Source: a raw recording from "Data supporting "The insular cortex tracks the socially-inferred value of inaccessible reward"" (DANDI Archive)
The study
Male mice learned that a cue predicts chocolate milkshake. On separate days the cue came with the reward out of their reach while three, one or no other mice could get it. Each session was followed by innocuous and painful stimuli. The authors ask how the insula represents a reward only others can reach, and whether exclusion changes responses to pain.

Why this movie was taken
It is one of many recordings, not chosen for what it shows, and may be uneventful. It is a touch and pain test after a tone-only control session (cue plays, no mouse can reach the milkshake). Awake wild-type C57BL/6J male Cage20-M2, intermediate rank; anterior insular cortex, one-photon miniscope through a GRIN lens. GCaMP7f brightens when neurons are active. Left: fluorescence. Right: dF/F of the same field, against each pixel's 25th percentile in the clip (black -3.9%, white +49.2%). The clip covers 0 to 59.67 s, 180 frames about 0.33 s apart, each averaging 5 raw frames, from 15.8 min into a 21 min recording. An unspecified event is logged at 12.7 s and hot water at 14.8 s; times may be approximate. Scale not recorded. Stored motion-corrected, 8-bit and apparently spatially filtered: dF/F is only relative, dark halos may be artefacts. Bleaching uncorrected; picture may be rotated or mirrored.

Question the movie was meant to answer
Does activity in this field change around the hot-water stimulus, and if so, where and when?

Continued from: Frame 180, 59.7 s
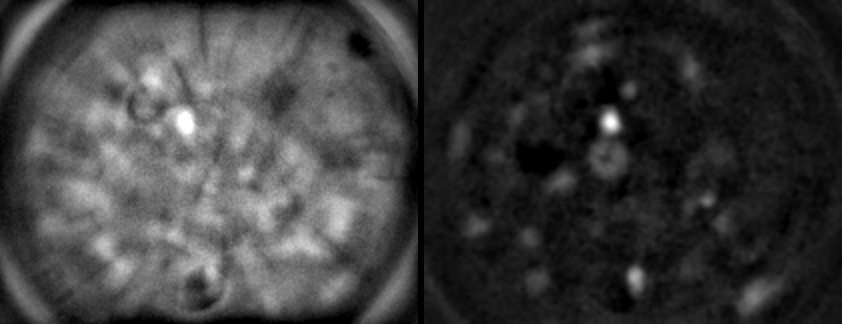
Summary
Anterior insular neurons receive thalamic input about temperature, pain and body state and exchange signals with amygdala and prefrontal cortex. Spiking admits calcium, so GCaMP7f brightening reports their firing. Here the network stayed sparse while its active members kept changing. Several groups were active at 0 s, partly rose together from 5.3 to 7.3 s, and had mostly quieted by 11.7 s. New sources rose from 10.3 s, and more between 12 and 14.5 s, before the hot water logged at 14.8 s. A pointed central source rose at 15.0-16.0 s and again to a plateau at about 23-24 s. Other neurons then took over, including one near the centre that peaked at about 37 s. After a quieter spell around 45 s, a neuron switched on at 46 s, fired again from 51.5 s and stayed bright to the end. Most strong signals lost half their height in about 4-6 s whatever their timing, so slow fading probably reflects calcium clearance as much as tapering firing. Onsets and stepwise climbs are the safer signs of spiking. Staggered onsets suggest cell-specific inputs or thresholds. Arousal, movement or recovery behaviour could contribute, but none was measured here.

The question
The movie answers this partly. One central neuron changes with suitable timing: the pointed source starts at about 15.0 s and peaks near 16.0 s, making it the best candidate heat response. A source near the lens edge also climbs to 18.7 s, but it had begun by 13 s. The field as a whole does not step up: about 9% of sources rise clearly across the hot water, close to the 7% at an average moment, and two other mice's hot-water clips show no excess either. Recruitment is denser around the unspecified event at 12.7 s (about 12%), yet some of it starts before that event too. Spontaneous insular activity in anaesthetised mice can resemble nociceptive responses [PMC9452502], so similar turnover at 34.3, 49.7 and 59.7 s is a serious alternative. With approximate timing and one trial, heat cannot be separated from touch, arousal, withdrawal or spontaneous firing. A weak or distributed response remains possible, and spatial filtering could have removed a uniform one.

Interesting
1. One neuron above the ring-like source fires in two bouts (46-48 s and from 51.5 s). It is clipped from 52.7 s, but its edges peak near 54 s, lose about a third by 57 s and then hold level. This could be persistent activity supported by recurrent input or intrinsic excitability. Confidence in two bouts is high, in late sustained firing moderate, in mechanism low. Test with unclipped traces and repeated trials, then slice recordings with synaptic blockers.

2. Neighbouring sources often take over from one another, as at 26.7-28.0 s and 47-49 s. Local inhibition or different inputs could keep the active set sparse, but the fading partner may simply be clearing calcium, and chance or filter halos could mimic the rest. Confidence is low. Test with demixed, deconvolved traces from unfiltered data, shuffled controls and interneuron silencing.

3. Near the lower lens edge, a compact source and a tapered extension brighten from about 47 s and dim together from about 50 s. They could be a soma and its dendrite, with spikes spreading calcium into the process. Confidence is moderate, because movement sharpened the extension. Test with sparse labelling and two-photon imaging.

